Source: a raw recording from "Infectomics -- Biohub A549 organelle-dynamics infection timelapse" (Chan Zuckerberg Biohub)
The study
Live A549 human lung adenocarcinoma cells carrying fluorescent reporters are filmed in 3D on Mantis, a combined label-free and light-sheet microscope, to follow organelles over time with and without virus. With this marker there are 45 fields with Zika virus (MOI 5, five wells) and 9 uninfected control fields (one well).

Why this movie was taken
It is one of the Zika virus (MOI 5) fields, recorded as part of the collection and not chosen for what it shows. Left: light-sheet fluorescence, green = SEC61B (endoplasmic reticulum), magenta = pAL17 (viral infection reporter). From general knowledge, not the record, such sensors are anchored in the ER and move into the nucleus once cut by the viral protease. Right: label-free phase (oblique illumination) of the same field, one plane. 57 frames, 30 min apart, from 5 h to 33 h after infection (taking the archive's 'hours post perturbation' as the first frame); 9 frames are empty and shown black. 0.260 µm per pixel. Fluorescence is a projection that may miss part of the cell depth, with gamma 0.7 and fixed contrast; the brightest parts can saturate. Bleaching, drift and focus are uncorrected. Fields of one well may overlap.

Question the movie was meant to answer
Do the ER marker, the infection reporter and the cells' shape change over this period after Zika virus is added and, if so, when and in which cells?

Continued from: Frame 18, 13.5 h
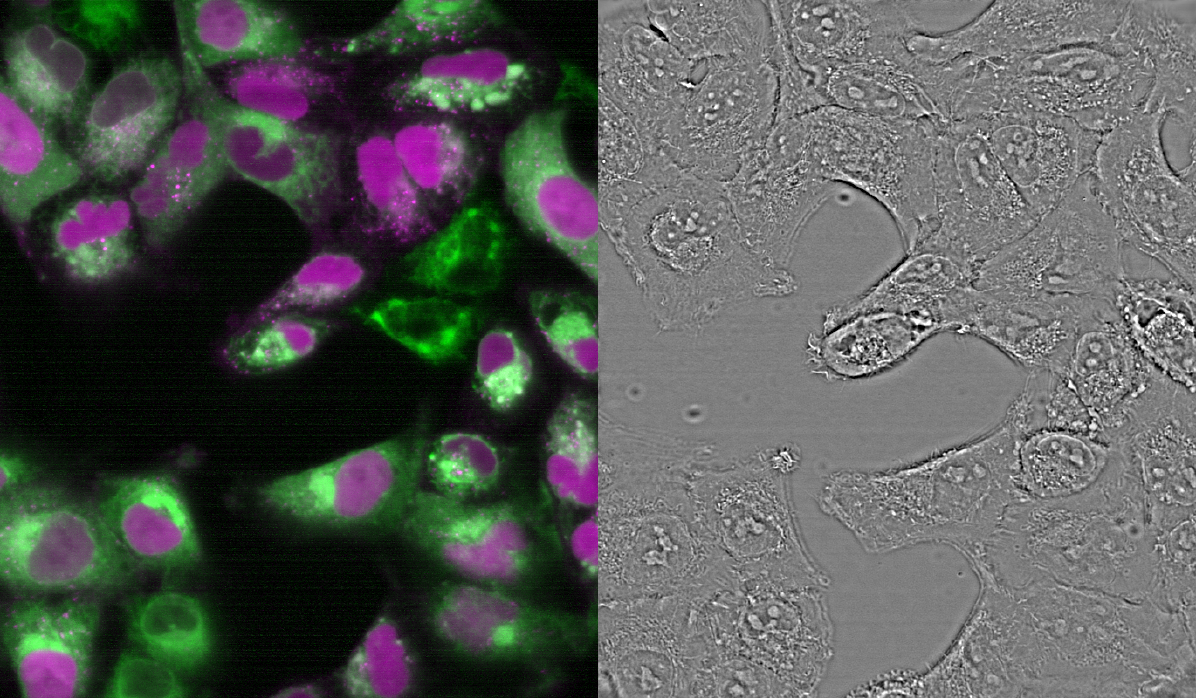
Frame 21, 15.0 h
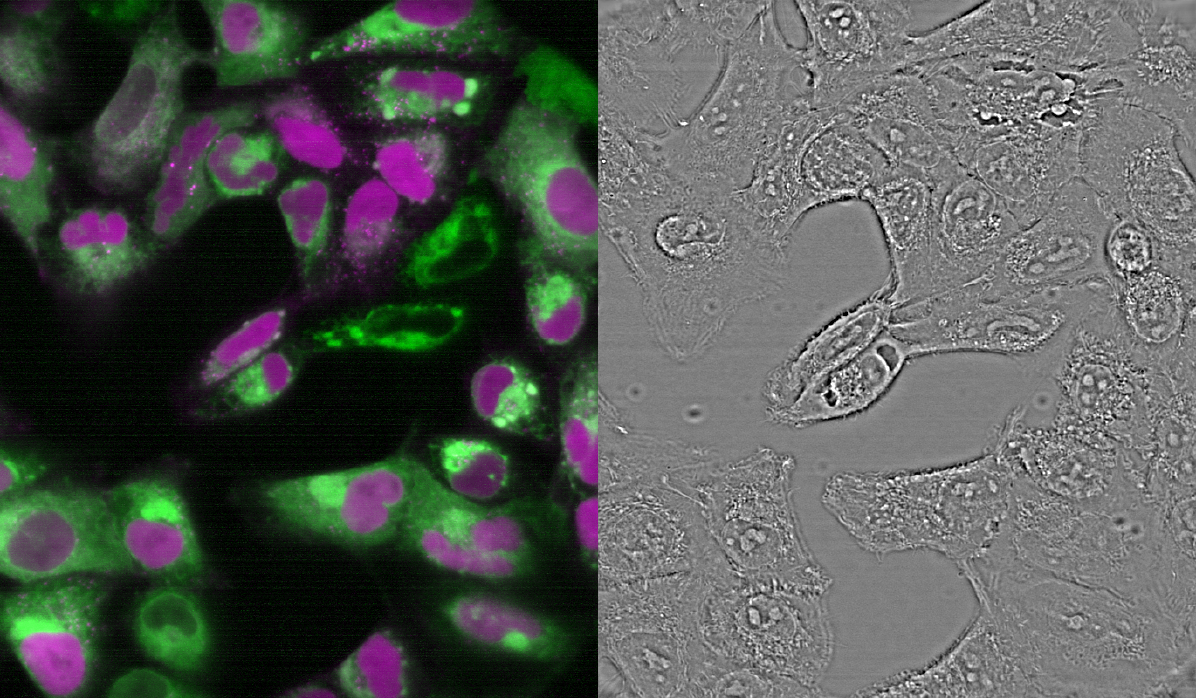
The large central cell divides despite its infection-like ER and nucleus, so these changes did not block mitosis. It retracts from its neighbours by 14.0 h, and two daughters replace it by 14.5 h. Its pAL17 dimming at 13.5 h may therefore have preceded mitosis rather than reflecting weaker protease activity. By 15.0 h both daughters' nuclei have regained pAL17, which mitotic mixing makes uninformative, but one curves around a dense SEC61B mass. The deformation thus returned within an hour, suggesting that remodelled ER was inherited or rapidly regathered.

Nuclear deformation also appears without division. The lower tapered cell's nucleus becomes notched beside its ER mass, and its neighbour's nucleus splits into lobes around another. In the upper globule-bearing cell, SEC61B collects into fewer, larger spheres, perhaps by fusion of ER whorls or aggregates. One SEC61B-only daughter stretches, stringing globules along its tail. The cell beside the open space develops clear cavities, probably vacuoles. Brightly pAL17-positive nuclei persist in the upper pair, while the upper-left daughter remains dim.

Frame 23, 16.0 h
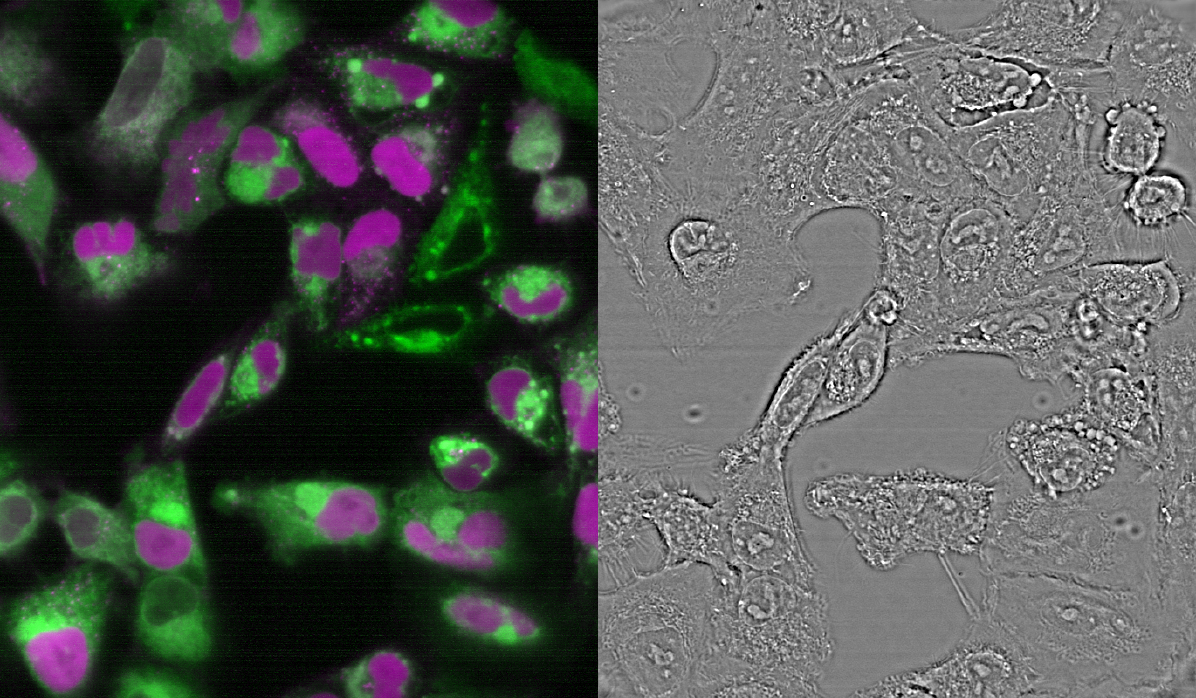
Two more cells with dispersed ER divide, while nuclear deformation advances in interphase cells. The large upper-right cell, whose nuclear pAL17 had nearly doubled since 10.5 h, retracts by 15.5 h and its pAL17 spreads into the cytoplasm, as expected when the nuclear envelope opens; by 16.0 h two blebbing round cells remain joined by a narrow bridge. A strong reporter response therefore did not prevent this mitosis. The lower-left cell also contracts, its ER excluded from a central gap, then yields two daughters with weak pAL17 nuclei. This loss reflects mitotic mixing, not reduced protease activity.

In the small right-edge cell, which has not divided, the nucleus bends from compact to crescent-shaped around a central SEC61B mass. In the central cell's upper daughter, the nuclear lobes become well separated by another. Dense ER probably indents these nuclei, though cytoskeletal force may contribute. The cell beside the open space loses its clear cavities as it elongates, so they were reversible, whether vacuoles or fluid-filled blebs. One SEC61B-only daughter extends a globule-bearing process. The upper pair keeps its bright pAL17 nuclei, so the infection-like signal persists.

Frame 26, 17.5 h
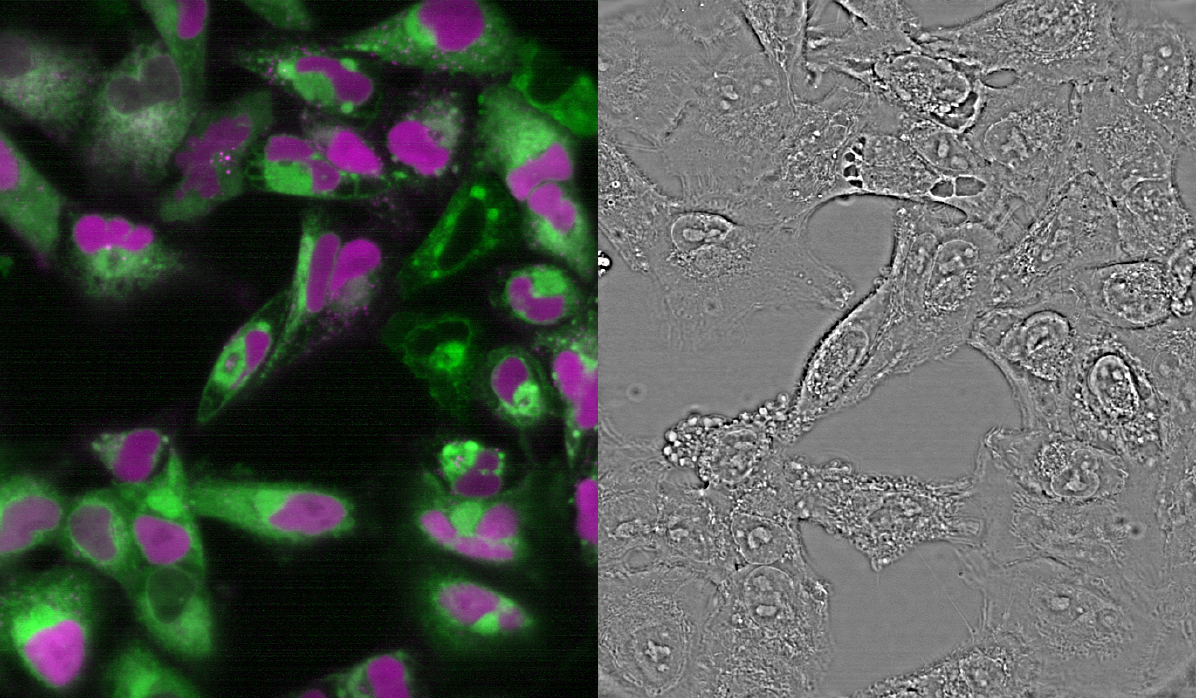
Infected-looking cells keep gathering ER beside their nuclei, while the recently divided cells rebuild theirs. The upper-right daughters respread by 16.5 h, and their nuclear pAL17 keeps brightening through 17.5 h; import after mitosis explains the first return, and continued cleavage may add to it. The lower-left daughters also regain nuclear pAL17, but less strongly.

The lower SEC61B-only daughter withdraws its process by 16.5 h, and its scattered globules give way to one dense mass that then indents the nucleus. Its sister keeps separate globules, so clustering probably follows contraction as well as ER remodelling. The dim upper-left cell's nucleus becomes deeply notched beside ER, showing that deformation need not wait for strong nuclear pAL17.

The central cell's upper daughter, with its lobed nucleus, develops clear, SEC61B-bordered cavities along its free edge from 17.0 h, perhaps vacuoles or gaps between stretched processes. The small pAL17-rich cell that had lain against the globule-bearing cell slides away toward the lower-left group and blebs strongly by 17.5 h, suggesting stress or contractility; death is not established.

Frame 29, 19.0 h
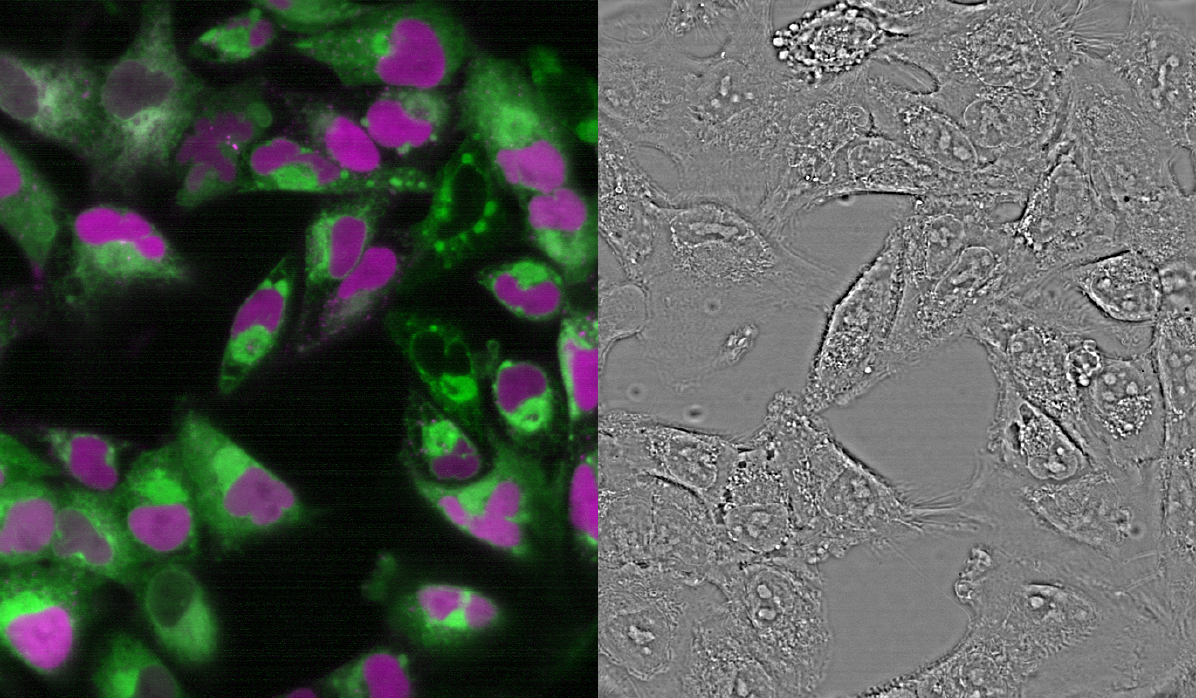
Infected-looking cells keep their ER packed against the nucleus while their surfaces bleb and recover, so surface disturbance is not yet a sign of death. The small pAL17-rich cell that blebbed at 17.5 h is smooth and respread by 18.5–19.0 h. The slender lower cell broadens into a triangle as a dense SEC61B mass becomes distinct beside its notched nucleus.

The upper cavities close by 19.0 h, and the cell strings SEC61B globules along a process. Similar clear cavities, some edged by thin SEC61B, open in two small right-hand cells at 18.0 h. They fade in one by 19.0 h but partly persist in the other, consistent with transient vacuoles or fluid-filled blebs. The uppermost globule-bearing cell retracts and blebs strongly by 19.0 h; its fate is open.

The lower SEC61B-only daughter keeps its indenting mass, while its sister's globules surround the nucleus. Bright nuclear pAL17 persists without a new field-wide rise, and no cell visibly divides.

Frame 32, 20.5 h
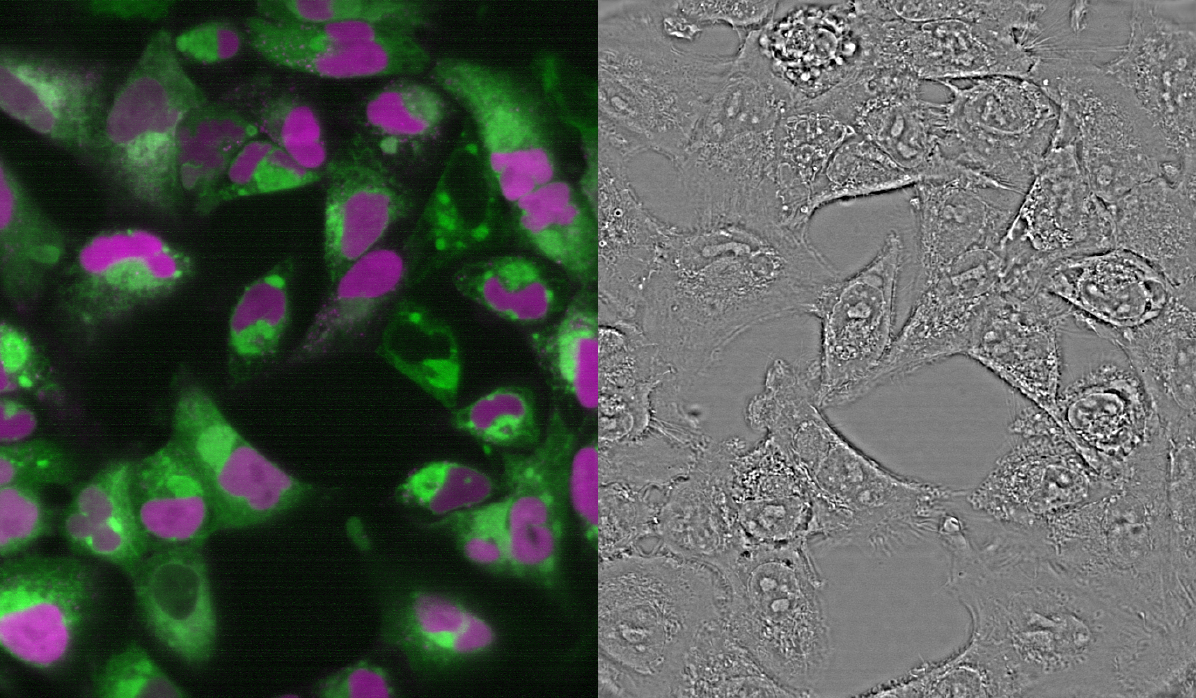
Infected-looking cells keep deforming their nuclei against dense ER, and one now shows sustained injury. The uppermost globule-bearing cell stays rounded and coarsely blebbing for the full 1.5 h, unlike the cells that recovered earlier. It retains a pAL17-positive nucleus beside SEC61B-bearing ER, so it may be dying, but lysis is not established.

Deformation also spreads to a weaker responder: one lower-left cell's dim, fairly compact nucleus becomes distinctly lobed by 20.0 h around a wedge of dense SEC61B. The large left-hand cell keeps a bright, lobed nucleus and gains small SEC61B globules beside it, while the tapered cell shortens and broadens without losing its ER mass, so respreading does not undo the compaction.

The cavity-bearing right-hand cell elongates and its cavities become inconspicuous, again suggesting reversibility; its neighbour contracts around a more crescent-shaped nucleus. Among the SEC61B-only daughters, the lower gathers ER at one end while its sister keeps globules. No cell visibly divides, and nuclear pAL17 shows no new general rise.

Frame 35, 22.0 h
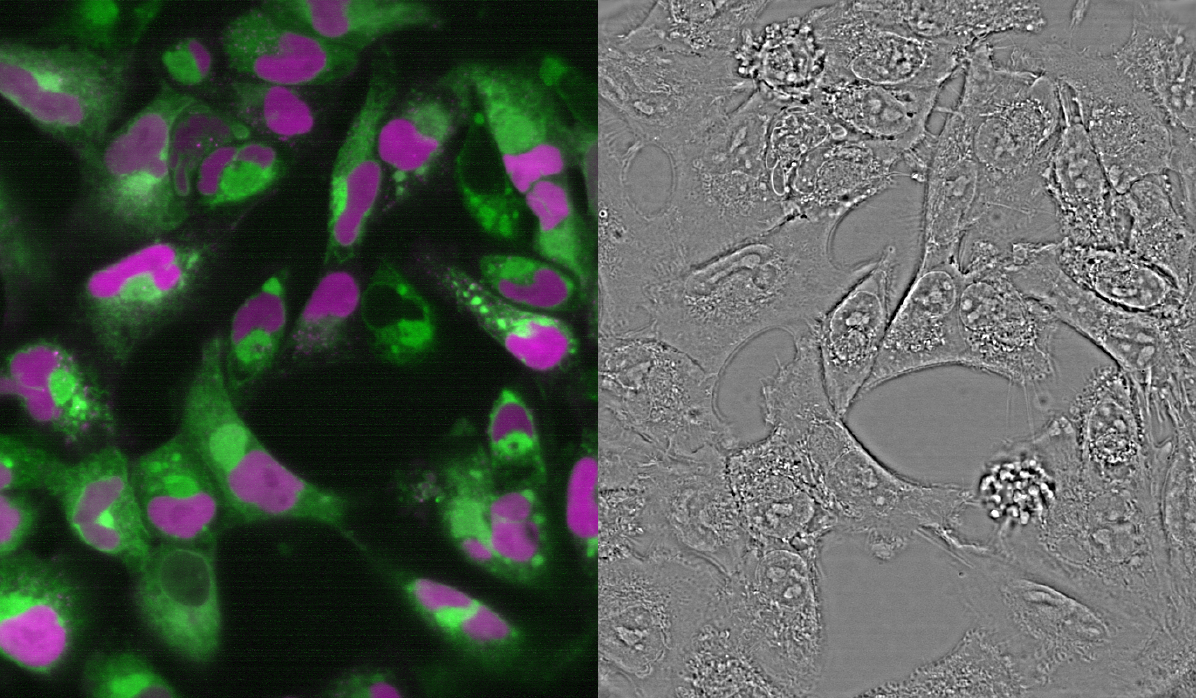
One infected-looking cell dies in this interval, the first convincing death in the field. At 20.5 h the small cell at the lower right of the open space was attached, with dense SEC61B beside a pAL17-positive nucleus. By 21.0 h it has rounded into coarse blebs containing ER, and its nucleus has shrunk and dimmed. By 21.5–22.0 h a cluster of beads remains in phase, with only faint reporter puncta. Such abrupt blebbing and shrinkage favours apoptosis, although lytic death is possible; the fading could reflect leakage, degradation or lifting out of the imaged depth. Viral damage or ER stress could be the trigger.

The uppermost blebbing cell behaves differently, retaining pAL17 in its nucleus and SEC61B-bearing ER after about 3 h. Neighbours with packed ER also survive: one elongates around a ring-like mass capping its nucleus, and a right-edge cell extends a process strung with SEC61B globules beneath a bright pAL17 nucleus. ER compaction alone therefore does not predict immediate death.

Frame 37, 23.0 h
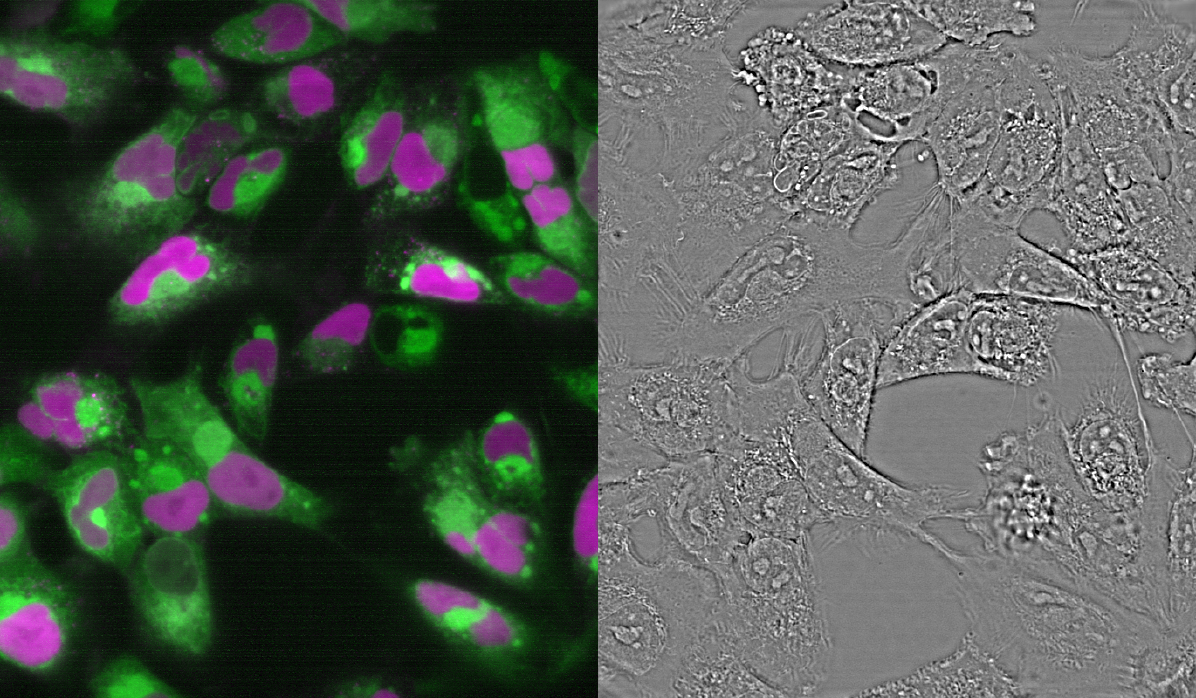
Infected-looking cells remain motile, and their dense ER is carried along or regathered as they change shape. The long upper-central cell withdraws its lower process by 22.5 h and broadens beside its neighbour by 23.0 h, its SEC61B mass still against the nucleus. Contraction can therefore gather ER further, but need not have caused the original compaction. The right-edge cell moves its bright pAL17 nucleus into the globule-strewn process it had extended, and SEC61B collects around the nucleus as a thin cytoplasmic sheet spreads ahead. Strong reporter signal and remodelled ER thus coexist with working motility.

The rounded SEC61B-only daughter shows a second dark, rimmed compartment beside its ER mass, either a nuclear lobe or a vacuole.

The dead cell's beads loosen without reporter recovery. The uppermost blebbing cell looks less rounded in phase, but its pAL17 nucleus becomes smaller and fainter. That could mean progressing injury or a focus change, so recovery is not established. No cell visibly divides, and nuclear pAL17 shows no general rise.

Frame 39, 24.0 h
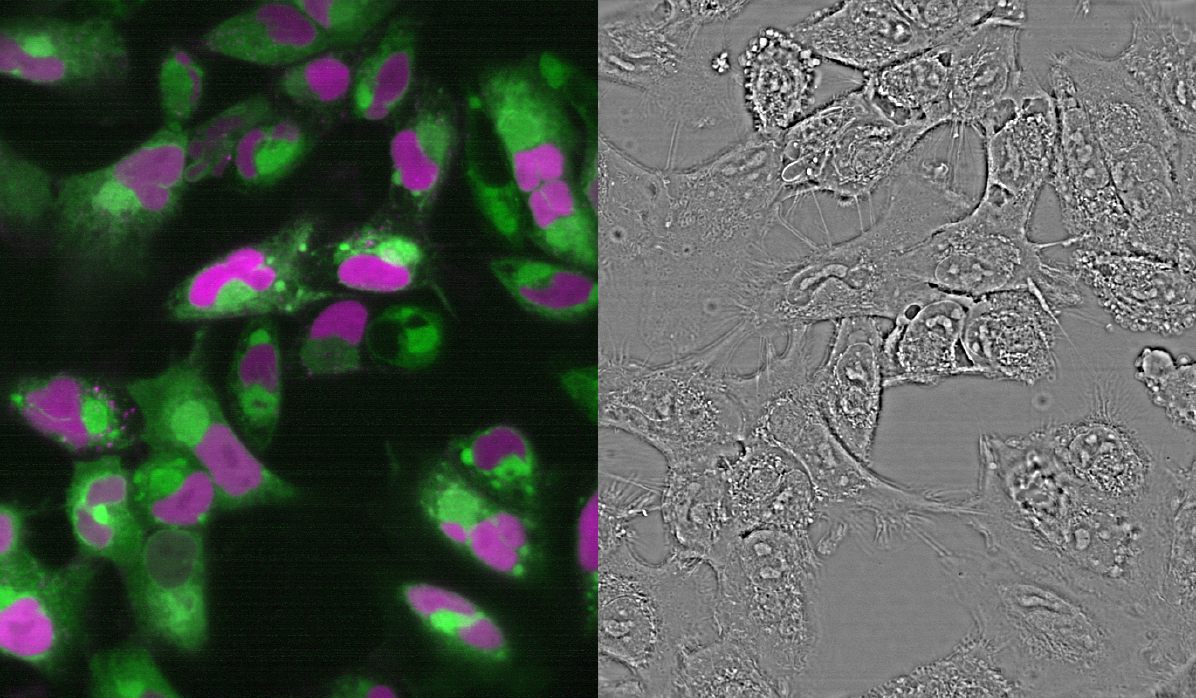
The two cells with the brightest nuclear pAL17 are still actively migrating, so strong reporter signal and remodelled ER have not stopped adhesion or contractility. The right-hand one releases its long trailing process by 23.5 h and compacts as its cell body advances. By 24.0 h it has respread, and many of its scattered SEC61B globules have given way to a dense mass against a flattened nucleus. Tail retraction probably helped gather ER that was already remodelled. The left-hand cell advances toward it, carrying globules into new processes, while its nucleus stays bent around the ER. The upper pair also separates, leaving retraction fibres.

The uppermost blebbing cell rounds more completely by 24.0 h, its pAL17 nucleus now a thin crescent, so its less rounded look at 23.0 h was not recovery. A SEC61B-bearing cell at the right edge newly rounds and forms large blebs; earlier recoveries leave its fate open. The SEC61B-only daughter's smaller compartment narrows, slightly favouring a vacuole. No cell visibly divides, and nuclear pAL17 shows no general rise.

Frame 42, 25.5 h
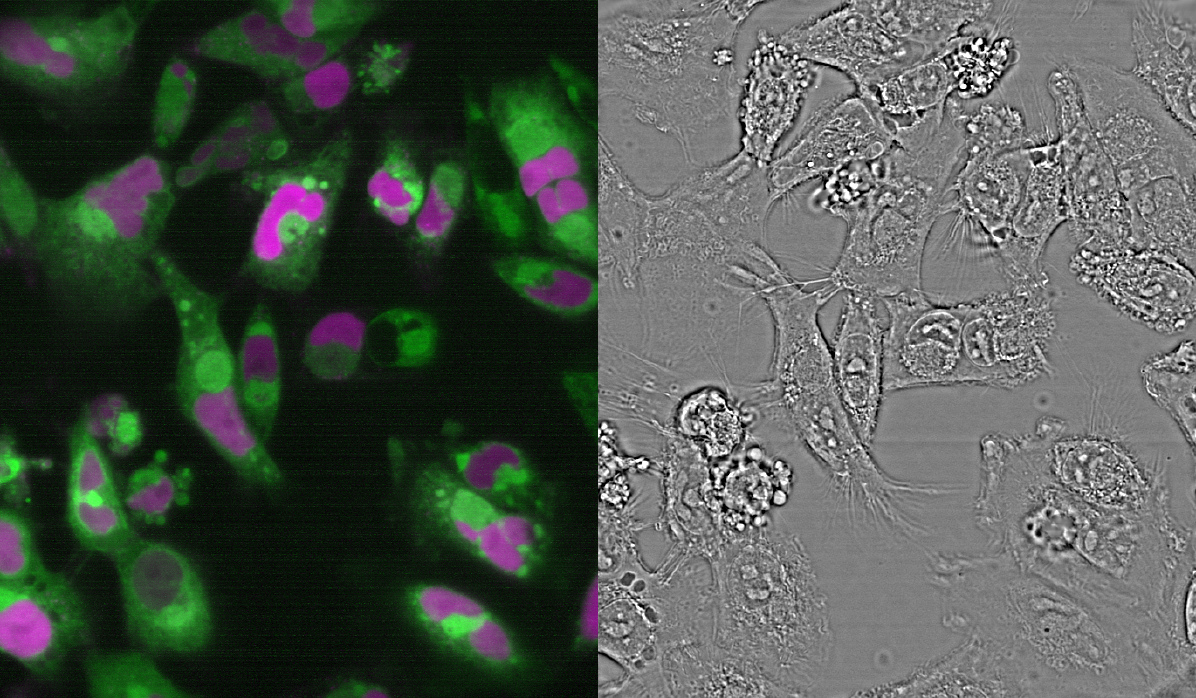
Cell death becomes a cluster: several infected-looking cells collapse within 1.5 h. The upper cell whose nucleus curved around a SEC61B mass is attached at 24.0 h but a knot of blebs by 24.5 h. Its sister, the upper-central cell born in the same division at 14.5 h, loses its nuclear pAL17 by 25.0 h and is beaded by 25.5 h. The two migrated apart and still died within an hour of each other, which suggests that inherited viral load or stress may set the timing, though one pair could coincide by chance. Two adjacent lower-left cells shrink and bleb at 25.5 h; beaded remains also appear at the left edge. Apoptosis fits the fragmentation, but secondary or lytic death is possible. Where nuclear pAL17 fades, SEC61B fragments or masses remain, perhaps because the freed reporter leaks out while SEC61B stays in membrane; lifting or degradation could contribute.

Reporter strength does not predict who dies first. The two brightest pAL17 cells survive and migrate, although the right-hand one contracts and its smooth nucleus becomes strongly lobed. The right-edge blebbing cell respreads, so its injury was reversible. The uppermost blebbing cell elongates but stays beaded, so recovery remains doubtful.

